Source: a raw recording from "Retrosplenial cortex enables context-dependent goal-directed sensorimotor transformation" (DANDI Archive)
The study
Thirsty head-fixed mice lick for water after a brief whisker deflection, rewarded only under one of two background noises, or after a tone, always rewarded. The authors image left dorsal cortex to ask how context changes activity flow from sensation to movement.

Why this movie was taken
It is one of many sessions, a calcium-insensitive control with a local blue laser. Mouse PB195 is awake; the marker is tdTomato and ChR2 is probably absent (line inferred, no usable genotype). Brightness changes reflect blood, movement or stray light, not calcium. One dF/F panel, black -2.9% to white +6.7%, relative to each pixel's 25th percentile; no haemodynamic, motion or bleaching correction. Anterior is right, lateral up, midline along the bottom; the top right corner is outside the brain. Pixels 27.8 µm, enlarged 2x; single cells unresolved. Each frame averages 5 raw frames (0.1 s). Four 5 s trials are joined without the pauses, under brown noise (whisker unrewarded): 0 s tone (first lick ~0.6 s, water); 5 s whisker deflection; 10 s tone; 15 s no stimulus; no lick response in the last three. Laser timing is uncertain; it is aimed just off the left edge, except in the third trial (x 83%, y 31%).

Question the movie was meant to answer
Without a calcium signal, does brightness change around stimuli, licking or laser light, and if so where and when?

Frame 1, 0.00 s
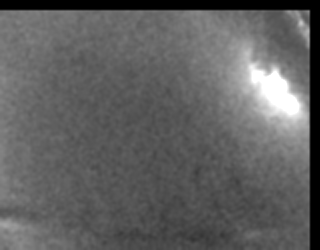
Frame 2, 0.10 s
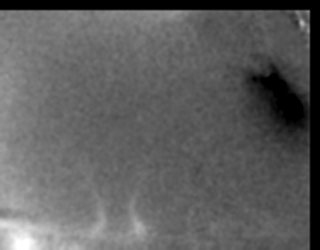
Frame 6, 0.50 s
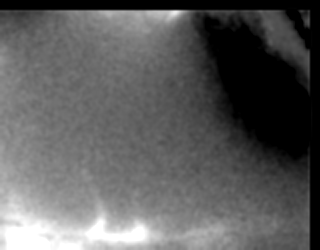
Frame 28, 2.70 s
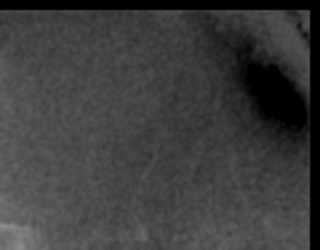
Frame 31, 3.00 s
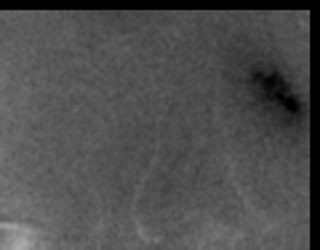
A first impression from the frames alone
Both tones are followed by a two-stage margin response: a core flip within 0.1-0.2 s, then a separate wide plunge by 0.4-0.5 s. Seen: at 0.1 s and 10.1-10.2 s only a small ragged core, matching the resting bright patch, falls below -2.9%. At 0.4-0.5 s and 10.4 s a much wider zone with a sharp outer and graded inner edge goes dark as the midline brightens. Inference: a fast reflex (startle, pinna, blink or jaw) may be followed by a slower orofacial or postural action. In a calcium session these could pass for an early sensory and a later frontal phase. Against stimulus-locking: summary notes say another session of this mouse showed no plunge to a tone, and a laser-free session showed one about 3 s after the nearest whisker stimulus. There are only two tones here.

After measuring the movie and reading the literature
Margin darkening after tones is one graded change
In a control mouse whose fluorescence cannot report brain activity, the front edge of the image darkened within a fifth of a second of two tones; the apparent small-then-wide sequence is mostly one graded pattern deepening past the display limit, perhaps caused by jaw or head movement, which was not measured.

The test that would settle this, aligning 20 ms frames with face video over many tones, could not be run. There are two tones in this clip, and a lag under 0.1 s would be invisible.

Thirsty mice often open the jaw about 0.1 s after a cue, and such effort can shift the brain or change the light path. In this tdTomato control no brightness change is calcium. The first reader saw a core at the front edge darken within 0.1-0.2 s of both tones, then a wider zone by 0.4-0.5 s, and proposed a reflex followed by a slower action.

The frames look like that in 2 of 2 tones. But the core exceeds both display limits, and a threshold on a steep gradient makes any gradual darkening look 'core first'. In never-saturated pixels the wide zone falls in the same 0.1 s frame as the core, by about 40% of its full change after tone 1 and 30% after tone 2, with similar fractions at 40-80 pixels. Amplitude decays with distance; extrapolating inward predicts the early inner drop well for tone 1, but falls 24-30% short at the second tone's first frame. The core may therefore carry a little extra there. A synthetic 0.2 s delay would have been obvious. Separate onsets: 0 of 2.

I checked six large plunges in two other movies. The unsaturated wide zones mostly share one course. In 3 of 4 PB198 plunges the wide zone dips while the core is still at or near white, so the order on screen reverses; in 1 of 6 the core flips one frame early, against my reading.

The shared course is uneven: partial fall, pause, deeper fall. Step maps are alike (r about 0.9) but not identical, and a ragged rim shows that the pattern shifts slightly. Staged movement is possible. It is not special to tones: 3 of 4 PB198 plunges show dip, rebound and deeper fall, after a whisker stimulus, a tone and no stimulus.

Nor are plunges tied to tones or scored licks: 3 of 4 tones had one (278 had none), and 5 of 8 plunges came without a lick response. A laser cause is unlikely: different aim, same step map (r 0.97).

Jaw or posture is the likeliest cause, from the paper's jaw timing and the known effect of licking on brain position (PMC12119086), but it is inferred. The paper's control figure, by caption, covers whisker trials only. What is left is a familiar caution about movement at frontal margins.

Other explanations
(1) Fast reflex then slower lick/posture action driving nearly the same pattern: about 20%. For: uneven steps after both tones; inner excess at f102; sounds can evoke movement in <50 ms (PMC9905016). Against: a dip, rebound and deeper fall occurs in 3 of 4 PB198 plunges, after a whisker stimulus, a tone and no stimulus (wide 0.39, 0.27, 0.77; 0.59, 0.37, 0.72; 0.67, 0.20, 0.50, then deeper), so it is not tone-specific. That no-stimulus dip falls at the listed laser offset (17.0 s).
(2) Independent zones with different onsets: about 10%. For: core ahead in 1 of 6 other plunges; core-only dark flickers in 269 and 278, which low amplitude could also give; residual shapes. Against: 0 of 2 tones here.
(3) Haemodynamic: <5% for onset; 0.1 s onset, change outside the brain, abrupt recovery.
(4) Laser light: <5%; different aim in the two tone trials yet step-1 maps match at r 0.97; off-edge trials 2 and 4 lack plunges. Laser timing is uncertain.
(5) Splice jump: unlikely; the change starts in each trial's second frame and then deepens.

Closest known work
Nearest: PMC12119086 (passages opened): activity-independent GFP changes with behaviour; says licking/chewing are among the strongest drivers of brain movement. Same: non-calcium brightness changes with behaviour. Differs: GFP, visual/locomotion task, mainly haemodynamic; no margin plunge. Left as new: only the shape and timing of this margin artefact in these few recordings.
PMC8285666 (passages opened): tdTomato controls in a whisker-lick task, small task-related changes, some positive at midline and frontal regions. Differs: averages; no anterolateral plunge in passages read.
PMC9905016 (passages opened): sounds evoke stereotyped movements, some <50 ms. Differs: electrophysiology and video.
PMC13313688 (passages opened): source; control maps for whisker trials, by caption.

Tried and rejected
One fixed map with saturated pixels imputed: 93% of variance but underpredicts early black area (f2 0 against 0.04). Core predicted from the wide zone failed at f2 and f102-103; rerun with the field centre subtracted it agreed, so whole-field drift probably caused much of the failure, but clipping limits the test. Exponential extrapolation assumes its form: good for tone 1, 24-30% low at f102; fit ranges of 45-70, 45-80 and 50-80 px gave the same picture. Weak half-crossings in 278 and 375 were not counted as plunges. Not possible: lick rhythm (0.1 s frames too slow), 20 ms frames, face video, other sessions' tones, a chance rate from random times. Display and averaging: clipping hides when the core's fall ends and largely creates the two-zone look; 5-frame averaging hides lags under 0.1 s; the clip's 25th-percentile baseline, with about 22% dark frames, sets where zero lies but not onset order; four joined trials make a tiny, selected sample.

